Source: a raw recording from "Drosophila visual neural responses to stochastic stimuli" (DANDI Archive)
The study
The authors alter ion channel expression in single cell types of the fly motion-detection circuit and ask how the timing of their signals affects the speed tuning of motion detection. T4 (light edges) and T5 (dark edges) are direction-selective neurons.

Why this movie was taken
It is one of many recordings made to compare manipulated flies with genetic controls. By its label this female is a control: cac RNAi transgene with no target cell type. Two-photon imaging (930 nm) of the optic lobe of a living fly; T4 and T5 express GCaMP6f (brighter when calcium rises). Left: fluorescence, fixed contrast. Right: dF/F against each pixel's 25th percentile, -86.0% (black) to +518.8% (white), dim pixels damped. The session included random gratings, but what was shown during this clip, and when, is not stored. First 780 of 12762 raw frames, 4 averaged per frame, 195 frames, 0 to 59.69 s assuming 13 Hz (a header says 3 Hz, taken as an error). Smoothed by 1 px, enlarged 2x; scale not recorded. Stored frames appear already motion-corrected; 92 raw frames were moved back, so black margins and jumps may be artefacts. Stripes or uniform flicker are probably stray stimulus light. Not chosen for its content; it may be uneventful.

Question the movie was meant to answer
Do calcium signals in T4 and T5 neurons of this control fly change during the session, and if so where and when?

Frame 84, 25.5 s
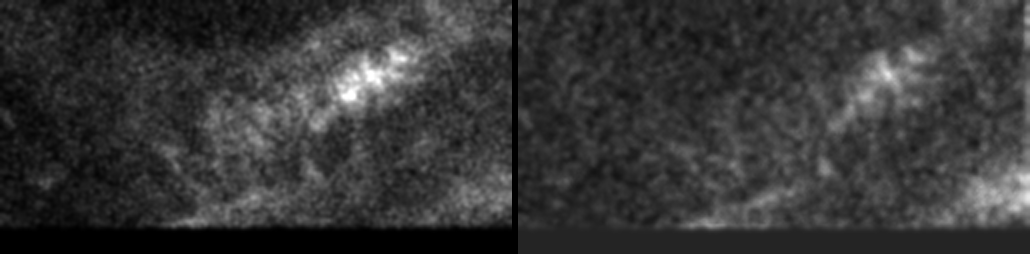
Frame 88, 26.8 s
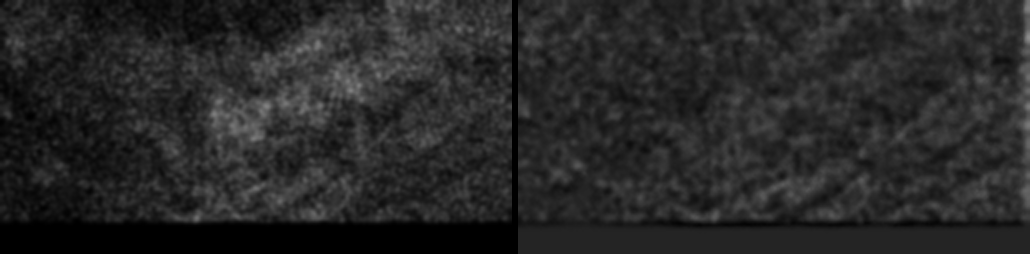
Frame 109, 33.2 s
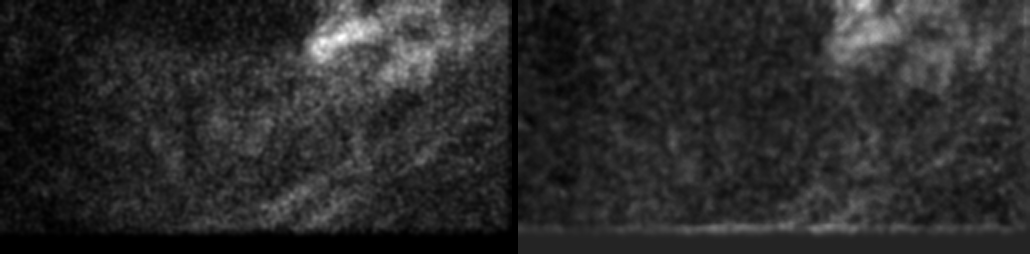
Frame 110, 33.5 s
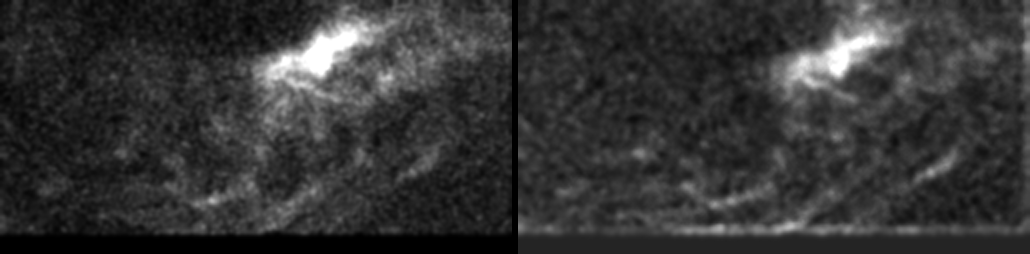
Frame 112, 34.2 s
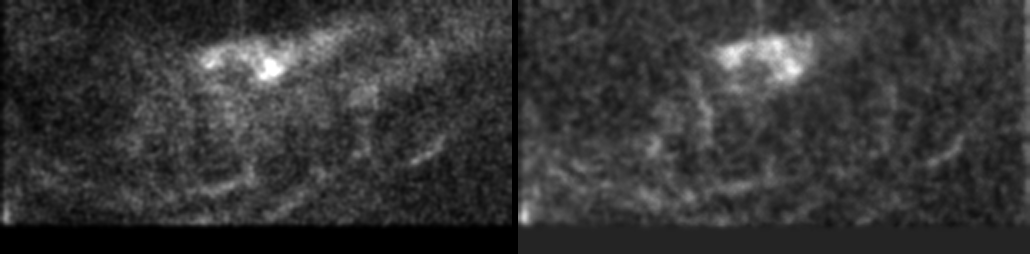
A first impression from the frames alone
Patch across the border lights up in waves 2 and 4 only, whichever way the edge travels. The notes set this patch aside twice as insecure, but the two sightings fit together. It is bright at 25.5 s, when wave 2 is in the far half of the band, and at 45.5-45.8 s, when wave 4 is in the far half going the other way. It is not evident at the matching moments of wave 1 (12.9-13.5 s) or wave 3 (33.2-33.5 s). If sweeps are mirror images about 12.3 s apart, the patch is active about equally long after the midpoint of sweep 2 and before the midpoint of sweep 4. That is what a fixed place on the retinotopic map, indifferent to direction, would do. Responding only on every second pass would fit selectivity for light or dark edges. Inference: these may be T4 or T5 dendrites or axon segments of one polarity in adjoining neuropil, with both opposite-direction subtypes pooled. Tissue movement at the image edge remains the main rival.

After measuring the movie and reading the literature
Corner patch responds to darkening, not brightening, sweeps
In one fly, a patch at the edge of the picture flashed sharply in both of two sweeps that fell in darkening periods, in opposite directions, and in neither of two brightening ones, as known dark-edge motion neurons (T5) would do, though this was not clearly seen in five other flies.

First, what is missing. The claim needs later passes of the same stimulus, a stimulus log, flies labelling T4 or T5 alone, and a second fly. None could be had: 780 of 12762 raw frames are supplied, and an identical lower-right box shows the pattern in 0 of 5 other flies, whose fields of view may not include this tissue.

What is seen: in one fly the lower-right patch flashes sharply in 2 of 2 waves that fall in darkening periods and 0 of 2 in brightening ones. Its fastest two-frame rises are 36/156/13/119 for waves 1 to 4, and the four largest rises of the minute all belong to waves 2 and 4. The two effective waves run in opposite directions, and activity crosses the patch with each, at a similar place of the wave in the band. That is a piece of retinotopic map excited by both directions.

Polarity is inferred from the darkest pixels, which brighten before wave 1, dim around wave 2, brighten at wave 3 and dim after wave 4; other flies share the sequence. Stray screen light is the simplest cause.

T4 dendrites answer light edges in the medulla, T5 dendrites dark edges in the lobula, while their terminals sort by direction in the lobula plate. The band does sort by direction. The lower-left corner prefers brightening waves here and clearly in two other flies, weakly or noisily in two more, not in the last. T5 dendrites therefore explain the patch best, but the anatomy is untested.

Measurements against: a slower rise follows wave 1 and another comes near 22 s, mostly in shifted frames. An uncorrected sum makes wave 1 nearly as large as wave 2. A tile test does not single out the patch: nonsense pairings of waves give equally strong tiles in the band. With four waves, chance sorting remains possible.

Could processing make it? Averaging four raw frames blurs timing, and moving frames back hides the patch in frames 39-42 and can disturb the edge. But the patch is fully in view in wave 1 from frame 43 and in frames 149-151. Frames 83-85 are almost unshifted, and frame 110 in wave 3 shares frame 149's shift without the patch. The excerpt limits the count rather than creating the flashes. Depth movement remains unmeasured.

The nearest paper opened, PMC10673857, already imaged light-preferring T4 and dark-preferring T5 dendrites from one driver. The source article did not open. Nothing biological is left as new.

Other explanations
1. Tissue movement or registration at the edge, about 10%. For: slow bumps mostly in shifted frames; waves 3 and 4 both have 4-6 px downward residual shifts; depth movement cannot be measured. Against: frames 83-85 have residual vertical shift of 0 to -1 px; frame 110 (wave 3) has the same 4 px shift as frame 149 and no patch; survives alignment.
2. T5 axons or cell-body fibres rather than dendrites, about 15%. The broad diffuse shape favours dendrites, but cannot decide.
3. Chance sorting of four waves, about 8%. For: four events; nonsense pairings give tiles of equal strength elsewhere and clusters up to 99 px against 162 px. Against: time-shift null 0 of 179, which tests timing, not polarity.
4. Stray light, under 2%: it falls, not rises, around waves 2 and 4, and the patch is local.

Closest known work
Nearest, PMC10673857 (opened, passages): T4 dendrites in medulla ON-preferring, T5 dendrites in lobula OFF-preferring, one shared driver. Same: compartment by polarity. Differs: jRGECO1a and T4 and T5 dendrites imaged as separate compartments; here a border patch in a lobula plate recording. Left as new: nothing biological.
PMC5582866 (opened, passages): states ON/OFF, dendrite location and four direction layers. Differs: recorded in the lobula plate.
PMC6797552 (opened, passages): EM; T5 lobula-lobula plate and T4 medulla-lobula plate paths keep retinotopic order.
PMC13211874 (opened, passages): GCaMP6f in T4/T5 axon terminals; no such patch in passages read.
PMC5047565 (opened, passages): lobula plate direction maps with gratings.
PMC8371135, PMC6338461: search results only, not opened.

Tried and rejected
Polarity maps without stray-light subtraction: 1,3>2,4 map swollen to 5157 px (main) and 13402 px (rec_15982213); redone.
Hand-placed corner boxes, chosen after seeing the maps, replaced by identical untuned boxes: this removed the rec_15982985 dark patch and reduced clear lower-left repeats from three to two.
Spatial tile test: did not single out the patch.
Elongated element (rows 66-84, columns 202-222) as light-only: also active at 18 and 22 s. Candidate dark areas in rec_15982985 and rec_15982591 answer all four waves; rec_15982213 right edge also answers wave 3.
Mirror timing of sweeps: replaced by measured band position.

